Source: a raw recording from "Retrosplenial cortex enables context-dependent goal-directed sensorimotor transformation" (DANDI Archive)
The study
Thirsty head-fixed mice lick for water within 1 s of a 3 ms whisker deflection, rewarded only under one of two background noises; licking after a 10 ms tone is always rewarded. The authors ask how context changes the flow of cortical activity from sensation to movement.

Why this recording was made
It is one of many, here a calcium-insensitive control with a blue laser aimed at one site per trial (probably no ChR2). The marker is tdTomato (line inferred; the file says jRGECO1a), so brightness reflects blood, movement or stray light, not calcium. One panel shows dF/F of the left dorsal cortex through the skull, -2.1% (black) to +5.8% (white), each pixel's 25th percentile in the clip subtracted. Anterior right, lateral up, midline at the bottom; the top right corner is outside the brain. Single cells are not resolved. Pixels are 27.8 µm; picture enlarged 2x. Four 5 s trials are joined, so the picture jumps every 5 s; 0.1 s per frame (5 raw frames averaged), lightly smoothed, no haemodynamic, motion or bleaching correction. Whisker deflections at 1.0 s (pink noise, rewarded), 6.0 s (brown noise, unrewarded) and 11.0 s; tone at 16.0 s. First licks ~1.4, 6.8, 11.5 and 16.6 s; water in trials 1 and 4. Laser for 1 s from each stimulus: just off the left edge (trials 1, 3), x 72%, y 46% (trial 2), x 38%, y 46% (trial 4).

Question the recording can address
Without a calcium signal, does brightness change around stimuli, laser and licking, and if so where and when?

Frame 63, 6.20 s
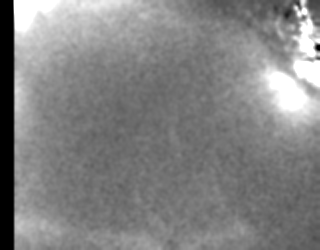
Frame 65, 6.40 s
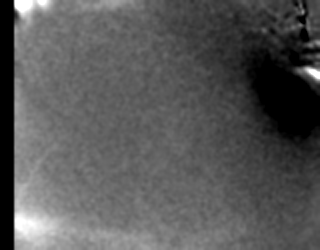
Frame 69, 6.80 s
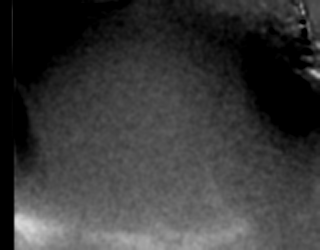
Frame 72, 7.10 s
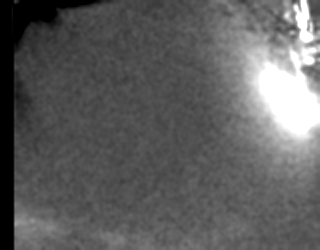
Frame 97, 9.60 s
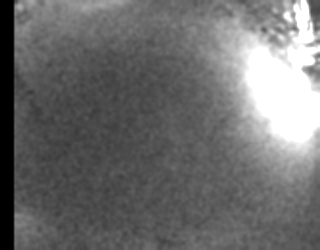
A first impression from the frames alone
The posterolateral corner separates watered from unwatered licking. Seen: after the unrewarded licks the corner falls below -2% and stays dark, from 6.5 s to about 7.6 s in trial 2 and from 12.3 s to the end of trial 3. In the watered trials it stays bright while the frontal and lateral cortex is black (1.7-3.1 s and 17.0-18.1 s; only a small dark nick at 16.4 s). Trials 1 and 3 share the laser site and a deflection but end with opposite sign, so neither explains it. Inference: the mouse may hold a different ear, temporal-muscle or head posture after omitted reward. With a calcium indicator this could pass for an outcome signal in posterior lateral cortex.

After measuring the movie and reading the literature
Corner darkening during licking does not track reward
In one clip the back outer corner of the image stayed dark after a mouse licked without getting water (2 of 2 trials) and mostly bright when it got water (2 of 2), but the same corner also went dark in both watered trials of another session of that mouse, so a movement artefact at the edge of the view is more likely than a reward signal.

The tests that would settle this, face and ear video and many trials by outcome, cannot be run here; the one same-mouse test that could be run came out against the reward reading.

A thirsty mouse licks after a whisker flick or tone while its cortex, labelled with a protein that does not report calcium, is imaged through the skull. The back outer corner was said to stay bright after watered licks and go dark after unwatered ones. In this clip that is true of the corner's tip in 4 of 4 trials: +4.9 and +4.1% with water, -0.7 and -1.3% without. It is much larger than noise. But it is 2 trials against 2, and the lateral margin beside it does not separate them.

Timing weakens the reward cause. In trial 2 the tip is dark by 6.5 s, before the lick at about 6.8 s, so water could not yet be missed. Across 10 lick trials in four movies the tip has started to fall by the first lick in 10. In another session of the same mouse, with a field that matches within 2 pixels, the tip goes to about -2.7% in both watered trials and in the unwatered one alike, and the wider corner is darker with water. The split thus repeats in 0 of 1 testable movies.

Three results go the other way. In trials 1 and 4 the tip rebounds at, or 0.2 s after, the first lick. Pooled over 10 trials the fall is larger without water (n = 3) than with (n = 7), although two of those three are the original trials and mice and display limits are mixed. And the sharp border is seen in this session only. I therefore leave about 10% for outcome-linked posture.

Movement at the field's edge explains most: steps of 3-5% in one frame, a jagged border that partly recurs, and close coupling to the lateral margin within each trial. Blood volume probably adds the slow dimming. Which tissue or object moves is untested.

Processing matters. Averaging five frames hides faster motion, clipping makes sizes lower bounds, and the percentile offset makes 'positive' and 'negative' arbitrary; none of these creates the order of trials. Choosing four joined trials could well have created the apparent outcome link.

The paper compares early evoked responses with these controls; late edge changes by outcome were not found in the passages read. That licking moves the brain and that fluorescence changes without an activity sensor are in print. What remains is an ordinary artefact, a caution for single-trial readings of the lateral edge.

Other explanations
1. Outcome-linked posture or drinking movement: for - 2 v 2 split, rebound next to the lick in trials 1 and 4, larger pooled fall without water; against - trial 2 is dark before its lick, no tip split and reversed wide corner in the same mouse. About 10%.
2. Blood volume: for - slow whole-cortex dimming (S1 to about -1.5% in trial 4) and visible vessels; against as the corner's source - one-frame steps and jagged edge. About 5% as main cause; probably adds the slow part.
3. Background-noise context: trials 2 and 3 are brown-noise whisker trials; trial 4 is probably in the same noise (inferred, the record lists noise at changes) yet bright. About 3%.
4. Laser: trials 1 and 3 share a site with opposite results; patch lasts to 14.9 s, laser ends 12.0 s. About 1%.
5. Drift or bleaching: tip returns to the white clip level at 15.0 s. About 1%.

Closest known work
PMC12119086 (opened, passages) is nearest: GFP fluorescence in mouse cortex changes with behaviour, mostly through vessels, and the authors state that chewing and licking are among the strongest drivers of brain movement. Same: behaviour-linked change without an activity sensor. Differs: no lateral edge patch or reward omission in what I read. PMC13313688 (opened): same data; controls lack the early evoked pattern; late edge changes not covered in the passages read. PMC6953699 (abstract only, not opened): temporalis movement causes optical artefacts in human speech recordings. PMC7076082 (abstract only): postural adjustments in head-fixed mice. Left as new: only the description of an edge artefact in this one recording.

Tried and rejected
Region sweep: the split holds for tip, wide and inner corner in this clip, fails in the lateral margin. My first draft said the second session reverses the split; this holds for the wide corner only, while the tip shows no split. Laser, drift and bleaching rejected as main causes. Field match between sessions tested with a positive control (a check was a failed script). Not possible here: rigid motion on raw frames, video of the face and ear, many trials by outcome. Literature searches gave general results only.

